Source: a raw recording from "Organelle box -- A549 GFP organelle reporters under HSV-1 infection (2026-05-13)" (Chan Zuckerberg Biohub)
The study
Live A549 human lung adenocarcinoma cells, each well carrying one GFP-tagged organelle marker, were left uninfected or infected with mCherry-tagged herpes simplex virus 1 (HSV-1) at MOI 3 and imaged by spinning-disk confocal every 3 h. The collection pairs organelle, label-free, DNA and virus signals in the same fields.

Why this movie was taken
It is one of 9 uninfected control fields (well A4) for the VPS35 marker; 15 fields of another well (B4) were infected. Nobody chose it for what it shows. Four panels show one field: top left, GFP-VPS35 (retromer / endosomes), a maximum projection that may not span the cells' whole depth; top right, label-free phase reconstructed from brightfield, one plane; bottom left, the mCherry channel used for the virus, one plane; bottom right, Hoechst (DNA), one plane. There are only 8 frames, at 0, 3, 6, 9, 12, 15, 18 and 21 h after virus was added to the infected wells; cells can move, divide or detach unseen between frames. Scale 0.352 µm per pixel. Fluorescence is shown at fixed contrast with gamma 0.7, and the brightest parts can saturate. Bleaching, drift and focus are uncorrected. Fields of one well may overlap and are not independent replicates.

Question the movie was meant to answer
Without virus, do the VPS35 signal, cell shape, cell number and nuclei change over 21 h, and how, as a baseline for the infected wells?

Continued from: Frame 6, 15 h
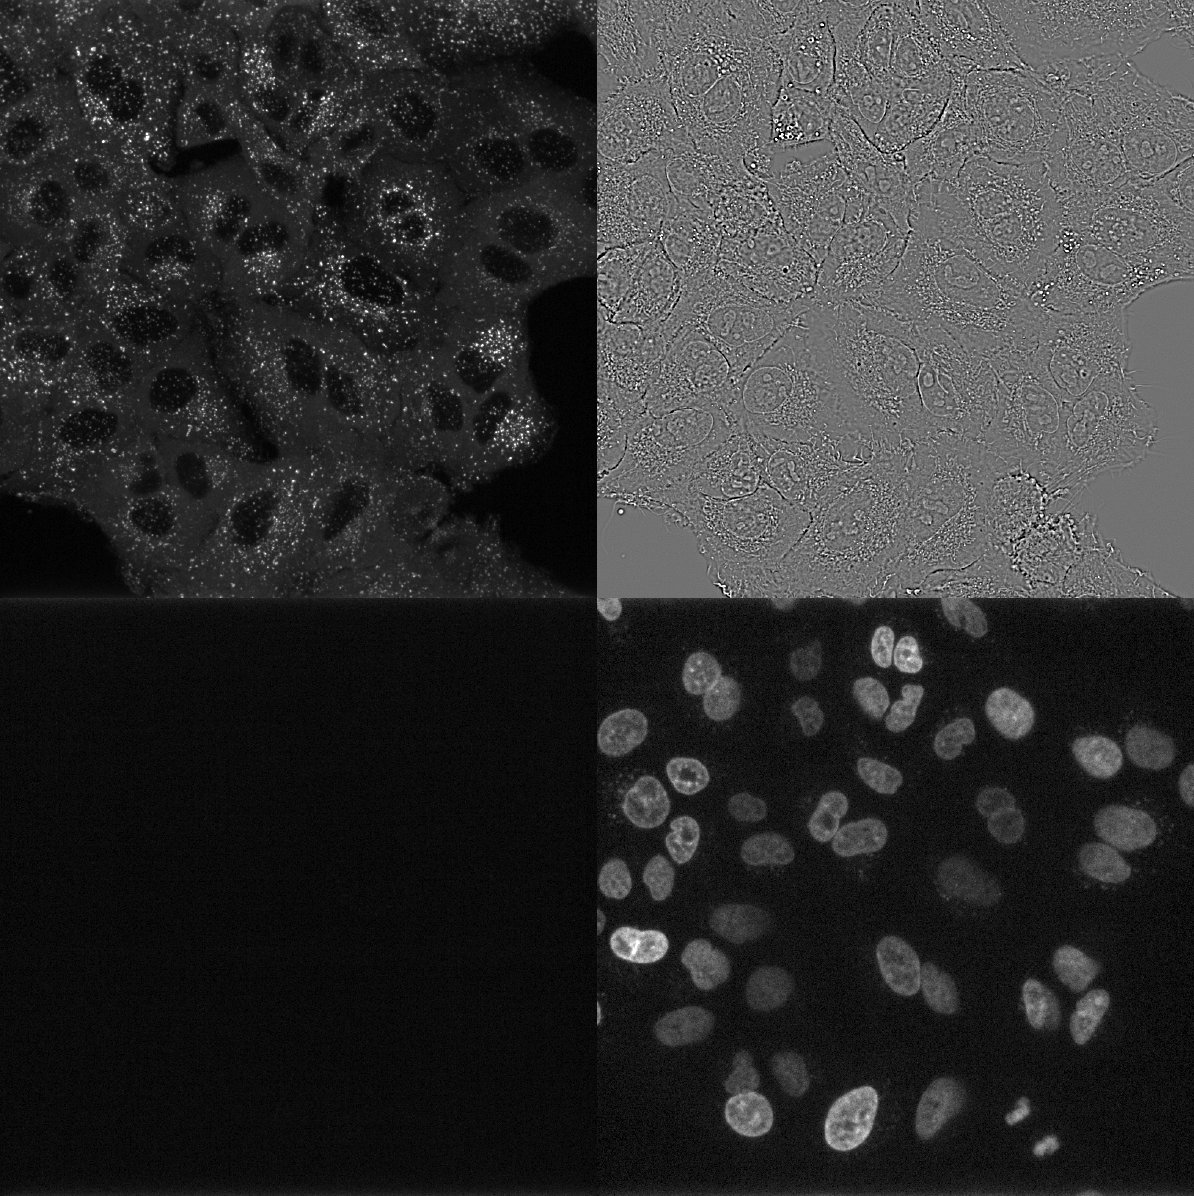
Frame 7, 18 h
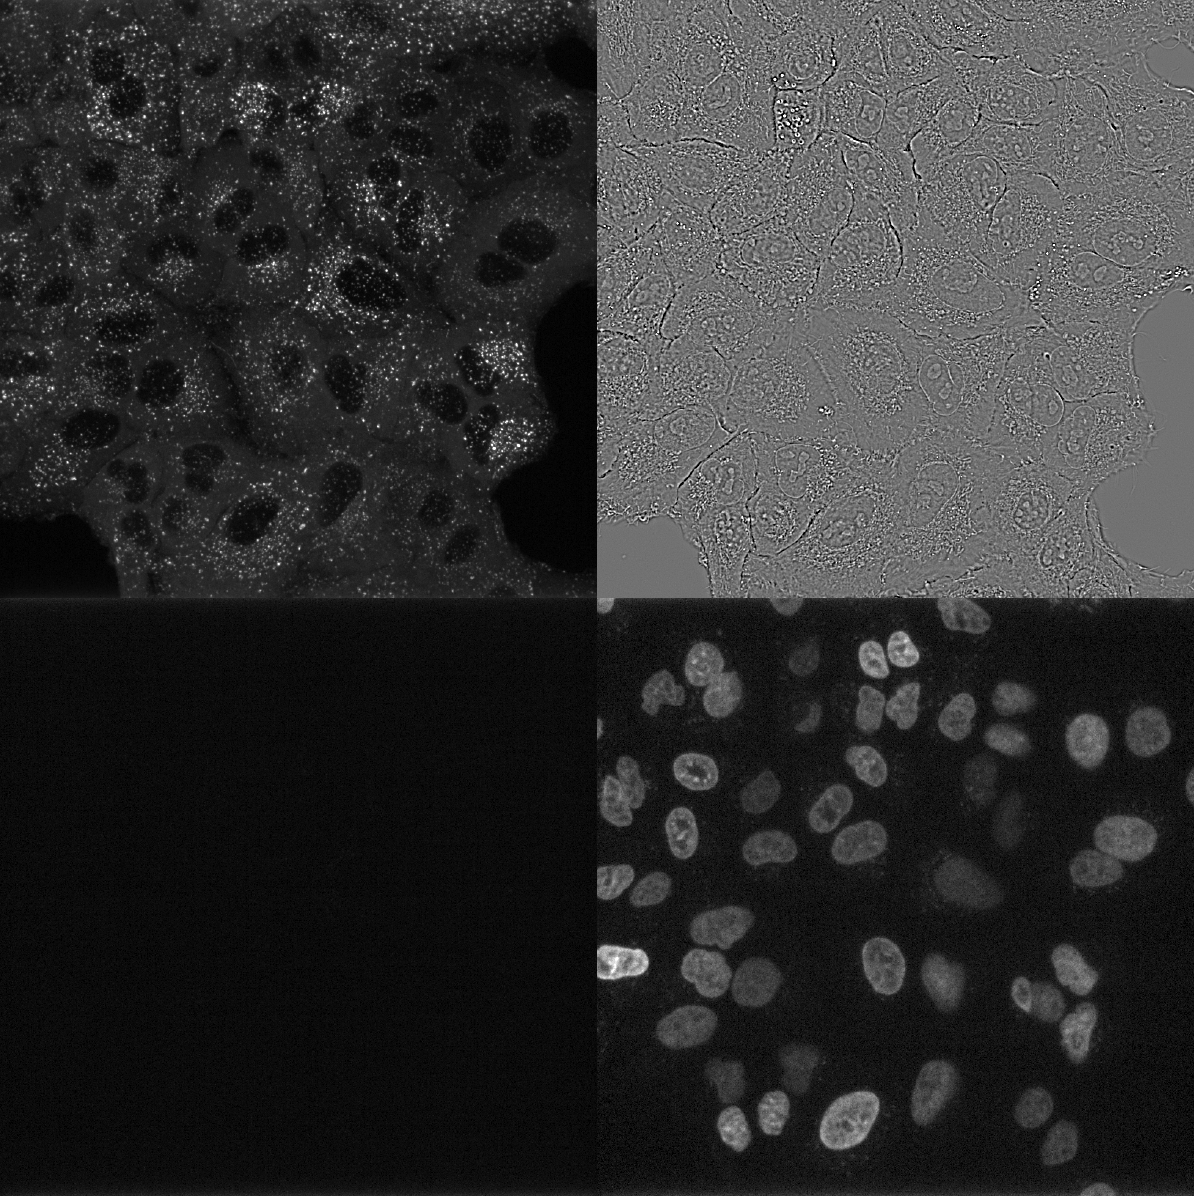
Cytokinesis at the island's lower edge has probably finished: the two compact chromatin masses are now small, round, decondensed nuclei, still about 15 µm apart, in flat cells without blebs. This supports blebbing there as a passing feature of division.

Three or four further divisions have probably passed through mitosis unseen. Single nuclei in the upper right, lower left and at the left edge have each given way to a smaller pair. Near the upper left a large nucleus is replaced by a small, lobed one, with its possible sister cut off by the field edge; movement at the edge makes both left-hand cases less certain. The lower-left pair comes from the partner of the satellite-bearing nucleus, which had divided by 15 h while this one was still intact. Such asynchrony suggests that the blebbed body seen earlier held two cells rather than one binucleate cell. The field now holds roughly 55 nuclei, against about 35 cells at the start, and none is visibly in mitosis.

Respreading and crowding have closed the upper gap almost completely and reduced the lower cleft to a faint seam. VPS35 stays dense beside the nuclei of the two edge daughters, so retromer endosomes remain gathered after mitosis. The neighbour's nucleus again shows a small bright body beside a larger dim one, which favours a lobe or overlap. mCherry stays blank.

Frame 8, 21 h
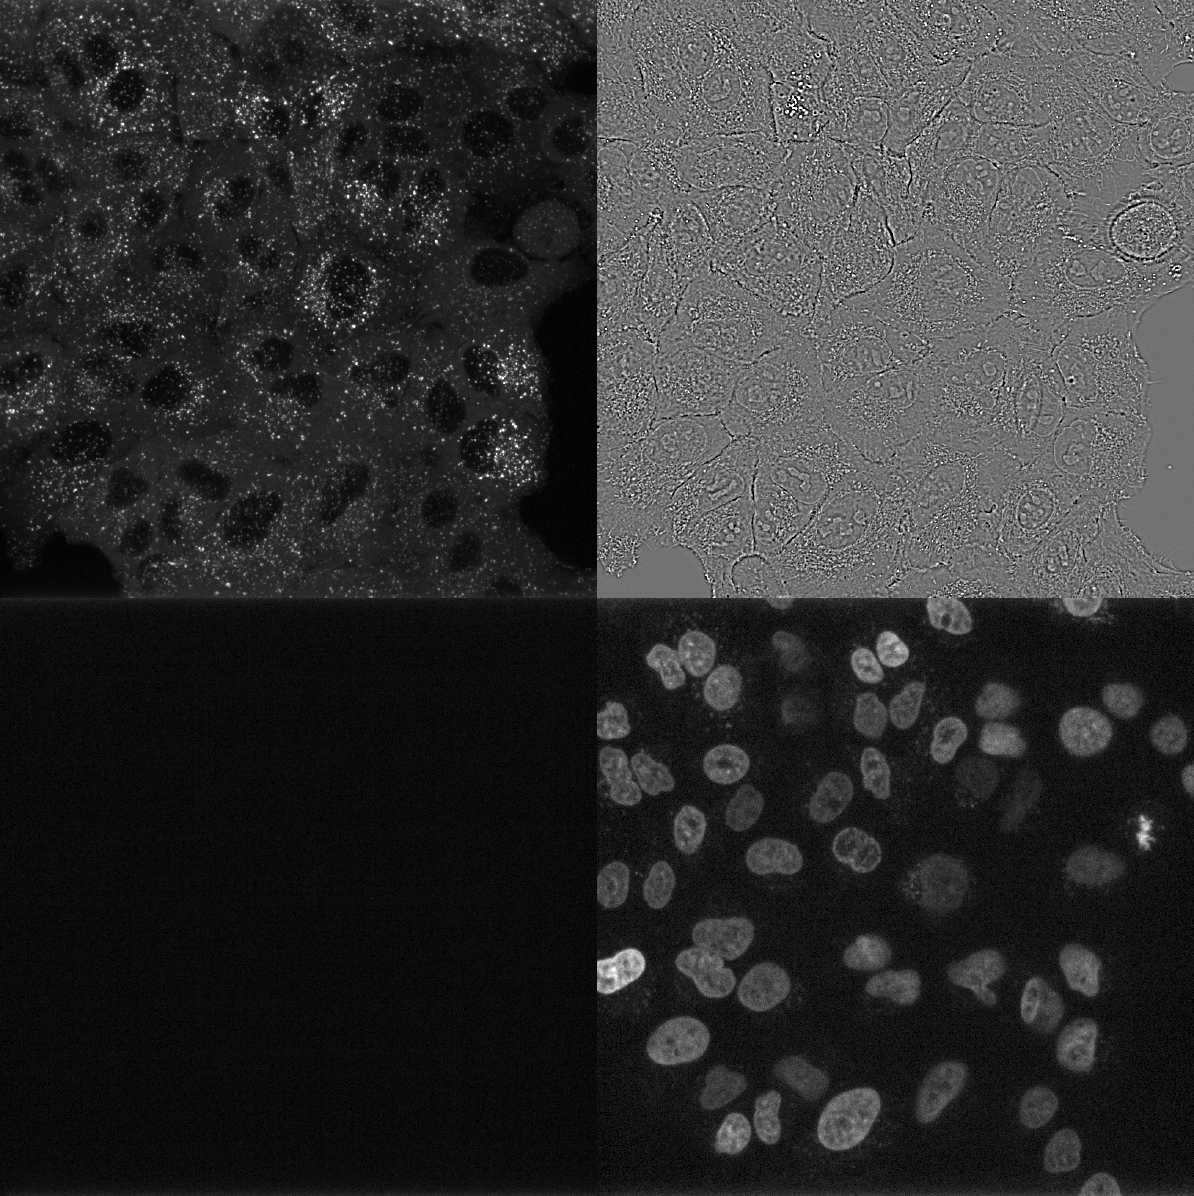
The uninfected cells are still dividing at 21 h. Near the free edge, one of two adjacent large nuclei is now irregular, intensely Hoechst-stained chromatin inside a round cell, probably prometaphase or early metaphase. This cell has retracted, leaving fibres and VPS35-poor ground beside it. Its VPS35 signal is mostly diffuse, with no clear nuclear exclusion, as expected once the nuclear envelope breaks down. Out-of-focus light from the rounded cell may hide puncta, but this cell already had fewer bright puncta than the rest of the sheet at 18 h, so the low number need not come from mitosis.

Two more divisions have probably finished: a central nucleus is now two, about 15 µm apart, and one in the upper right has also become a pair, about 20 µm apart.

VPS35 remains clustered on the free-edge side of the two edge daughters' nuclei. Cells now cover about 86% of the field, against 55% at the start. The mean VPS35 signal within cells is about a quarter lower than at 0 h, while the density of puncta has fallen only slightly; spreading, bleaching or focus could each contribute. Without virus, the baseline is therefore proliferation, crowding and brief mitotic rounding, with VPS35 punctate in interphase and mCherry blank.

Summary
These uninfected A549 cells behave as a proliferating epithelial sheet. Cells round up, divide, respread and re-form lamellae that meet their neighbours. About 35 cells at 0 h become roughly 55 nuclei by 18 h and 58 by 21 h, mostly through inferred divisions between frames, with some traffic across the field edges. Condensed chromatin catches others in progress: probable anaphase or telophase at 0 h, an edge-on metaphase plate at 3 h, prometaphase at 12 h, late anaphase or telophase at 15 h, and prometaphase or early metaphase at 21 h. Rounding, blebs and retraction fibres accompany several divisions and then disappear; the blebbed body at the left island's edge recovered without dividing first, and its two nuclei divided later, in different intervals. Lamellae join the islands by 6-12 h and close most internal gaps by 18 h, raising cell cover from about 55% to 86% of the field.

VPS35, the retromer subunit, labels cytoplasmic puncta, mainly endosomes, and a haze that is probably the cytosolic pool. In interphase its puncta stay outside the nuclei and often crowd beside them. In the 12 h mitotic cell they are scattered; by 15 h they have regathered beside both presumed daughter nuclei, probably as interphase microtubules re-form.

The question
Partly answered. Without virus, cell number rises about 1.7-fold and separate islands become a crowded sheet (0, 6, 12, 15 and 21 h). Interphase cells stay flat, while mitotic cells round up temporarily. Most nuclei remain in interphase; lobes and satellite bodies already exist at 0 h, so they cannot by themselves indicate infection. VPS35 stays punctate in interphase and redistributes in at least one mitosis. The mean VPS35 signal within cells falls by about 25% over 21 h, and by 26-33% in three other uninfected fields of the same well, while the density of detectable puncta falls by only about a tenth here. A decline of that size is therefore part of the baseline; it could reflect bleaching, cell spreading or focus. The mCherry channel stays blank at a contrast that shows clear virus signal by 9 h in an infected field. There, cell cover falls from 71% to 39% and the VPS35 signal within cells by about 55%, beyond the control drift, but one infected field cannot establish an infection effect. Nor can this single field give division timing at 3 h intervals.

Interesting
1. The VPS35-rich edge cell, already bright on its outer side at 0 h, probably produced two daughters with dense free-edge clusters (15-21 h). This could mean inherited endosome content plus polarity toward open space. The clustering is clear; lineage and cause are moderately to weakly supported. Track cells every few minutes with centrosome and Golgi markers, then make a fresh edge.

2. Mitotic cells differ in VPS35. Bright puncta persist in the 0 h anaphase or telophase cells and the 12 h prometaphase cell, but are lacking in the 3 h metaphase, 15 h telophase and 21 h cells. No mitotic stage explains this. The cells dividing at 12, 15 and 21 h roughly kept the puncta level they had in interphase, so cell-to-cell differences in endosome load may matter more than retromer leaving endosomes; cell height and focus also contribute. Confidence is low, from six cells. Take rapid z-stacks with an independent endosome marker.

3. Hoechst-positive specks lie outside some nuclei, notably beside a faint, large nucleus at 0, 6 and 21 h. They do not match individual VPS35 puncta, although the two channels sample different depths. They could be mitochondrial DNA, dye in lysosomes, micronuclear fragments or mycoplasma. The specks are fairly clear; their identity is unknown. Test with mitochondrial and lysosomal markers, DNase after fixation, and mycoplasma PCR.

